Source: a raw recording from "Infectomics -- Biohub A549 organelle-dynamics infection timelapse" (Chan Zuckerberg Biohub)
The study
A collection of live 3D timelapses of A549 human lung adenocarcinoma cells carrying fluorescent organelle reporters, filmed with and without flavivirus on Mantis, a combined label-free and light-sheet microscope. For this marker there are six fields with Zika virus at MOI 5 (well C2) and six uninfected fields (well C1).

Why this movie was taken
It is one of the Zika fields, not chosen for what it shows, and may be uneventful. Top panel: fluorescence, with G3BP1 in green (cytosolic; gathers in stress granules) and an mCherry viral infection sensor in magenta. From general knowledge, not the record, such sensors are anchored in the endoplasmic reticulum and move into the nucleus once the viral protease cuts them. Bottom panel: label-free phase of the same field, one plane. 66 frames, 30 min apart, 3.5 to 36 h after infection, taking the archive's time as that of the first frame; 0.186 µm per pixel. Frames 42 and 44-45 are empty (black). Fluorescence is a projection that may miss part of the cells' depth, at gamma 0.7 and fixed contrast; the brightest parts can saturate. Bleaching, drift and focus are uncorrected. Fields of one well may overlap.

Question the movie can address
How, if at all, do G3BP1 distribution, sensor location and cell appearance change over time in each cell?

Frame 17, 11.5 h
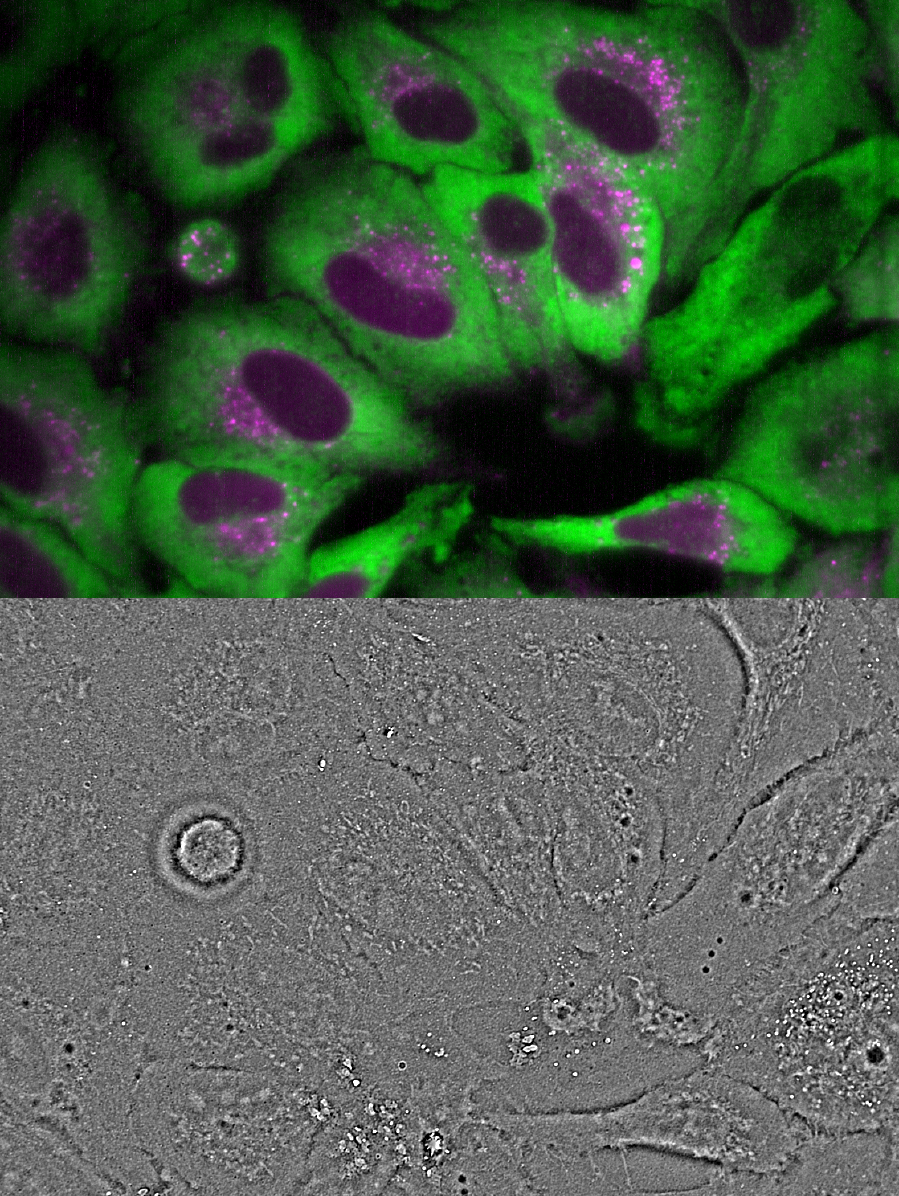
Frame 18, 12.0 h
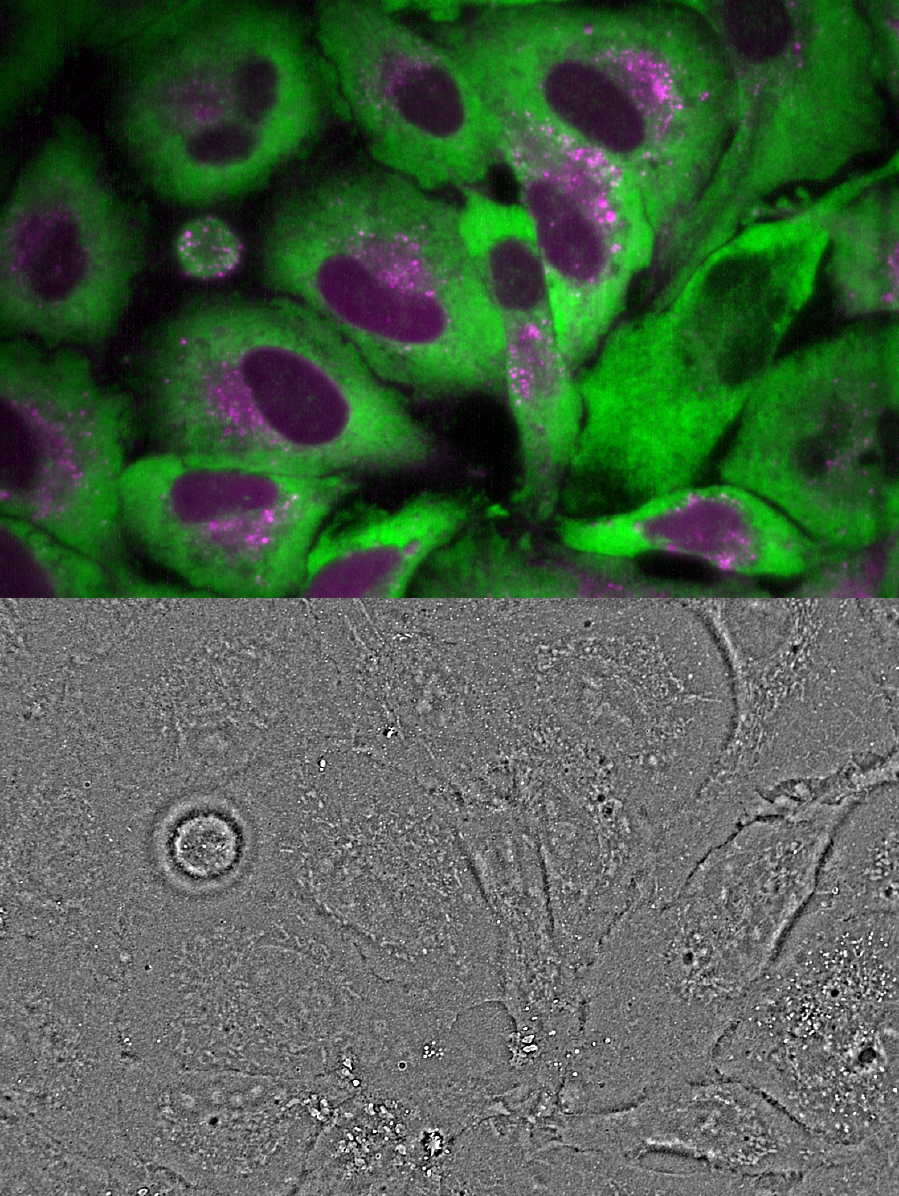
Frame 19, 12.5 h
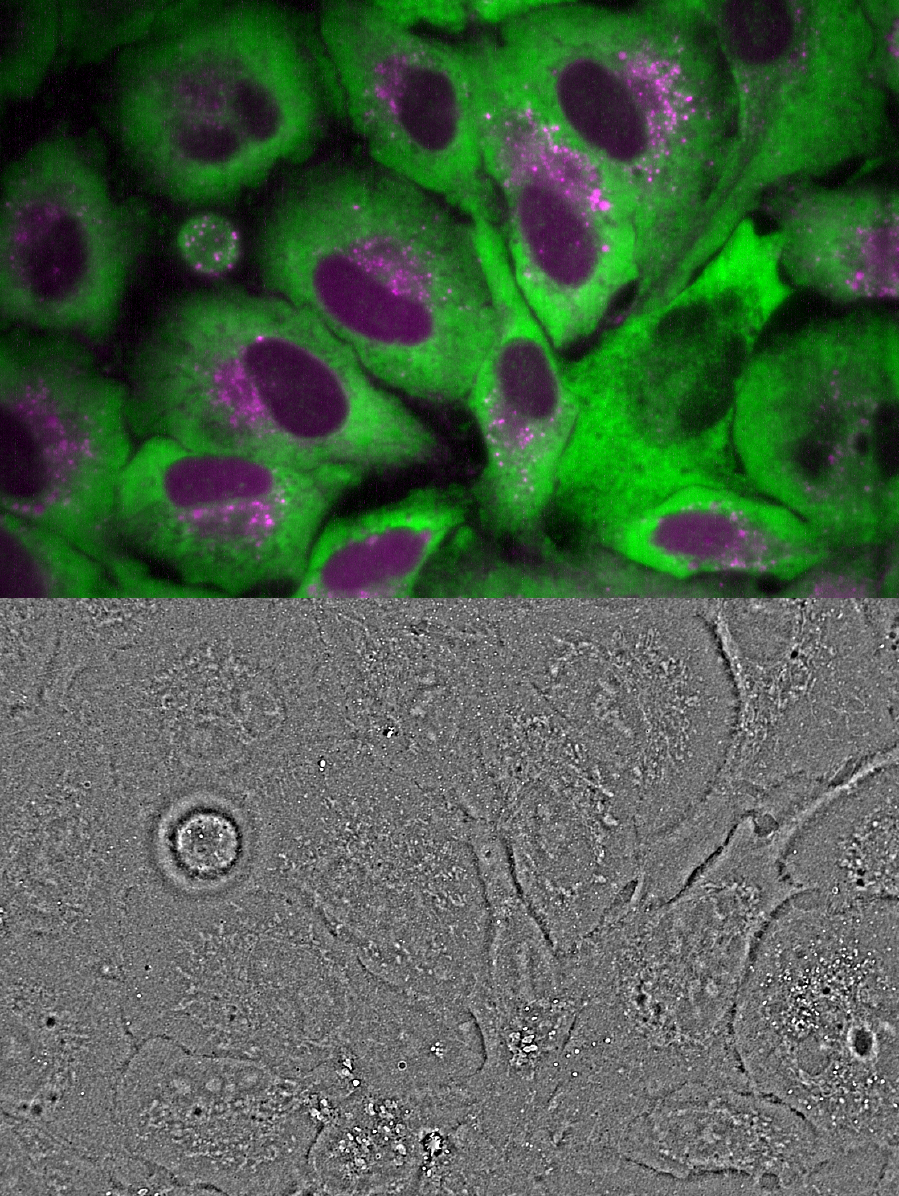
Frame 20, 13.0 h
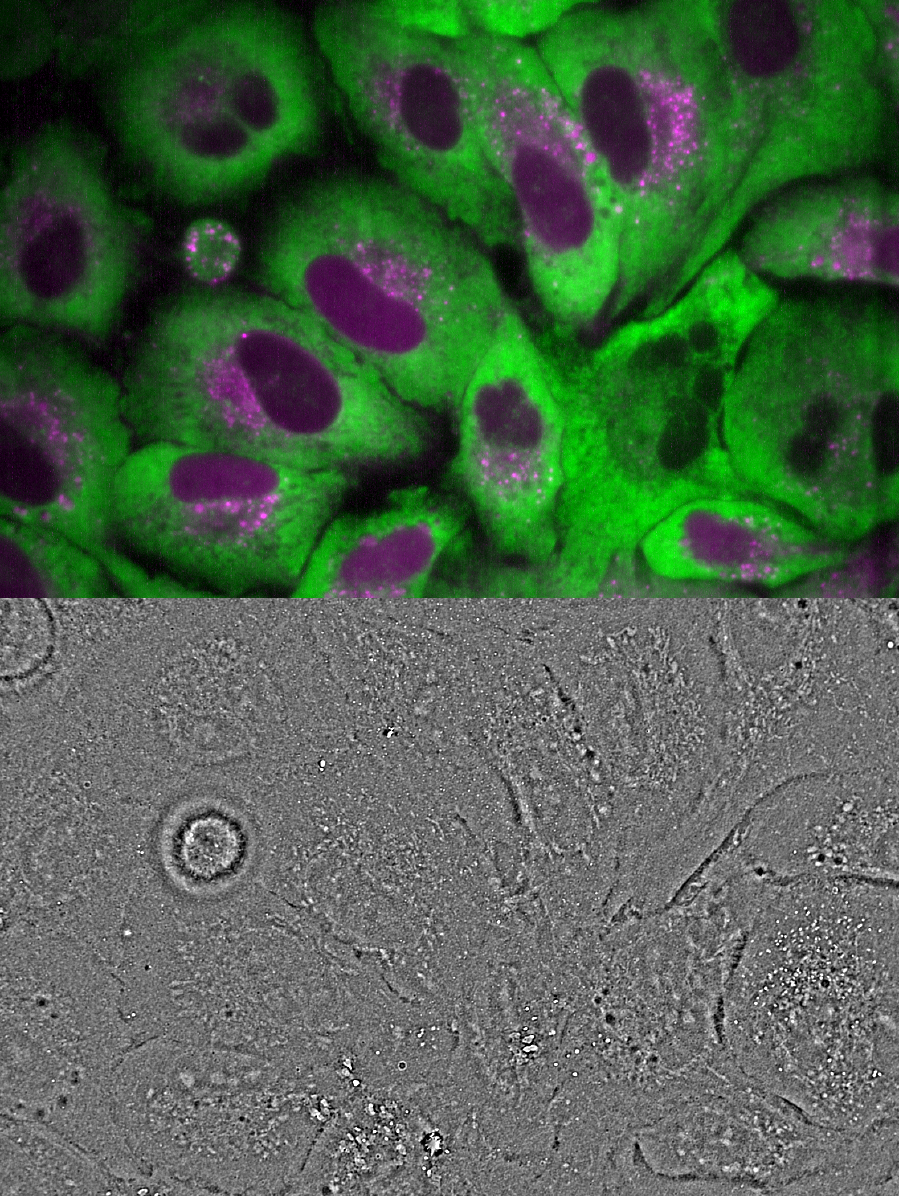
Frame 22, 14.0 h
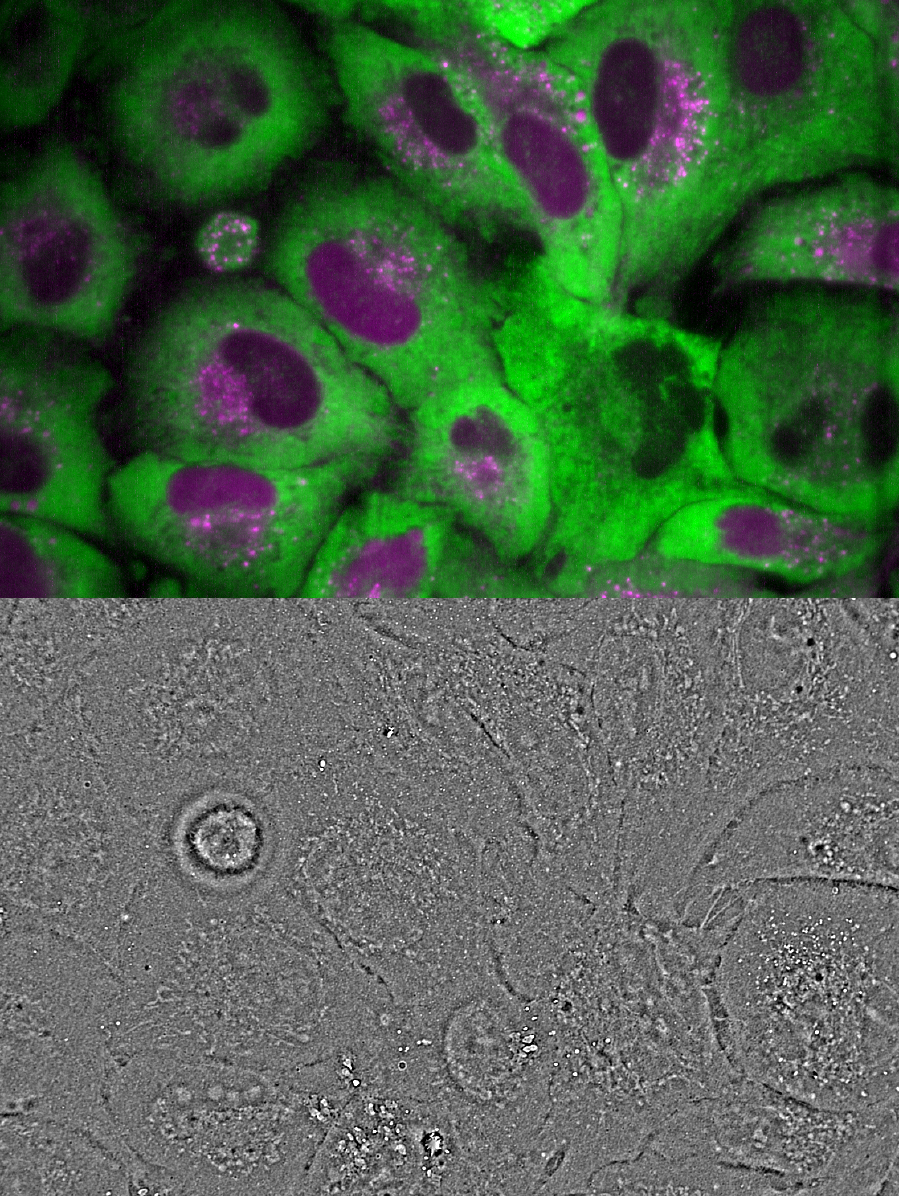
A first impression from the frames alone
Nuclear sensor rise precedes G3BP1 granules by four to five hours in the three cells where both can be timed. Seen in frames: onset pairs are about 11 then 15-15.5 h, 12.5-13 then 17.5 h, and 28.5-29 then 33 h. The lag is similar although absolute onset differs by some 17 h. Inference: each cell may run its own clock from protease activity to a translation-stall threshold, for example double-stranded RNA accumulation. Counter-examples are a bright lower-left nucleus that never forms granules and a dim-nucleus sister that does.

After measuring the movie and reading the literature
Sensor leads G3BP1 granules; no fixed delay
In 12 selected Zika-exposed cells that showed both signals, the viral-protease sensor began entering the nucleus before G3BP1 clumps appeared, but the wait ranged from about 3 to 16 hours, and none of nine cells in two other fields repeated the 5-hour wait seen in three cells here.

Tests that came out against, or were not run, come first. The lags are tighter than shuffled pairs (p = 0.03), which favours some coupling, though one late cell carries this. I timed three of six Zika fields, did not fit uninfected cells, and chose cells that had both signals. Cause and mechanism are untested.

An infected cell makes viral protease, which frees the sensor to enter the nucleus; some infected cells also gather G3BP1 into granules. The first reader saw the sensor lead by four to five hours in three cells and proposed a per-cell clock.

The observation holds in 3 of 3 cells: fitted lags are 4.9, 5.2 and 4.8 h, although granules appear at 15.5, 17.5 and 33 h. With a stricter sensor threshold they are 2.5, 3.5 and 3.0 h. Granules jump within one frame in two of the three and build over about three frames in the other.

The common interval fails elsewhere. In two further Zika fields the sensor also came first in 9 of 9 selected cells, but 0 of 9 had a lag of 4-5.5 h; they ran from 3.2 to 15.8 h, the longest being uncertain because of black frames. Over 12 cells the lag is 8.5 h with SD 3.5. Onsets correlate at 0.73, but 0.12 without the late daughter. Why the three agree is open; chance in a small sample is simplest.

The order is less secure than 12 of 12 suggests, since fit windows ended near granule onset. Two more granule cells showed no visible rise, giving 12 of 14 scored. One lower-left nucleus stayed bright without granules for 25.8 h; three other granule-free cells are weaker cases.

Strong granule counts were seen in the infected well only: late maxima per nucleus are 22-65 in four Zika fields and 8 and 10 in two uninfected fields, against an early background of up to 14. Uninfected nuclei can also vary by 2.57-fold at the 90th percentile, so a modest rise alone is not proof of infection.

My inference is that infection leads to both, with a variable delay. The puncta may be RNase L-dependent bodies, which wild-type A549 cells are reported to form, although stress granules are also reported in 10% of Zika-infected A549 cells (PMC10830107). Phospho-eIF2alpha, double-stranded RNA and PABP staining, and PKR or RNase L knockouts, would decide.

The record has no paper. The nearest opened paper times a protease sensor alone in single dengue-infected cells (PMC9640912); pairing it with G3BP1 in the same cell is what remains new.

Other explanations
1. One 4-5 h clock. For: 3 of 3 lags here; shuffle p = 0.03. Against: 0 of 9 other cells (3.2, 15.8, 10.4, 9.4, 9.2, 8.9, 8.4, 11.4, 10.1 h). A clock particular to this field, or different per cell, is not excluded. About 5% as a general clock.
2. Measurement makes the lead. For: a gradual rise is picked up early while granules must pass a visibility limit; a stricter threshold shortens lags by 1.6-4.2 h, mostly about 2 h; the fit windows favour early rises; rounding or overlying ER can lift nuclear signal in a projection. Uninfected tracks also vary: their max/min nuclear ratio is 1.35 (median), 2.57 (90th percentile), 3.64 (maximum) in one control, so fold-change alone is not proof of infection. Against: the lead stays positive in 12 of 12 at 1.5x, and bright nuclei do not increase in controls (1.2 to 0.9 and 3.2 to 2.7 per frame) but do in four Zika fields. About 15% for the order; certainly affects lag length.
3. The puncta are RNase L-dependent bodies, not stress granules. For: small and round; PMC10830107 says wild-type A549 make these in response to dsRNA. Against: it also reports granules in 10% of Zika-infected A549 cells, nearly all phospho-eIF2alpha positive. Cannot be settled here; roughly even. Compatible with the main explanation.
4. Imaging stress. Against: late maximum spots per nucleus are 8 and 10 in two controls, 22-65 in four Zika fields. Under 5%.
5. Granule cells without a rise: weak sensor expression, or a signal from neighbours. Unresolved.

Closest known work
Nearest: PMC9640912 (opened, passages): ER-anchored dengue protease reporter filmed live in U2OS; nuclear signal from about 8 h, still rising later, half-maximum times for 23 single cells. Same kind of sensor timing; the terms stress granule and G3BP returned no passage.
PMC10830107 (opened, passages): fixed A549; at 24 h 10% of Zika-infected cells contain granules, nearly all phospho-eIF2alpha positive. Same cell line, virus and marker; no sensor or live timing in the passages read.
PMC13497286 (opened, passages): live G3BP1-GFP films of MHV and SFV with virus-specific granule onset; field-average counts, other viruses, no protease sensor in the passages read.
PMC7008361 (not opened, abstract opening): RNase L-dependent bodies are small puncta distinct from stress granules.
PMC6613768 (not opened, abstract opening): Zika disrupts arsenite-induced granules.
Left as new: pairing both readouts in the same live Zika-infected cell, and the spread of the delay in 12 cells. The search was limited.

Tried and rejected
Not run: onset detection in all six Zika fields (four opened, three timed), the same fit on uninfected cells, a blind census of granule cells, and any staining or knockout. The call budget is spent.
Automatic tracks broke at divisions, crowding and black frames, so cells were seeded by hand and granule onset was read by eye.
Spot counts have a background of up to 14 per nucleus in frames 1-12 of Zika and 12 in control fields. In three timed cells (002000 lower right; 002001 top and the mid-field daughter) peaks near granule onset are around or below that, so those onsets rest on the images.
The longest lag (002000 upper right) spans black frames 44-45: counts climb from about frame 41, granules are clear at 46, so its 15.8 h could be about 14 h. One 002001 cell (9.2 h by fit) is 5.0 h at 1.5x. Two 002001 cells come from a division inside the fit window.
Of the four cells scored as granule-free, only the lower-left nucleus is secure: the 002000 cell followed 20.1 h has a late count rise to about 15, the right-edge cell is noisy before its fit and lost at frame 55, and the top cell has almost no baseline (starts at frame 46).
The dark-nucleus granule cell in 002001 (granules at frame 62) was mistracked and rests on images only.
Projection: a partial-depth projection could hide granules and mix ER signal into nuclei, weakening the granule-free cases and blurring sensor onset. It is unlikely to create granules at different frames in different cells. Frames are 30 min apart, so onsets are good to one frame at best.

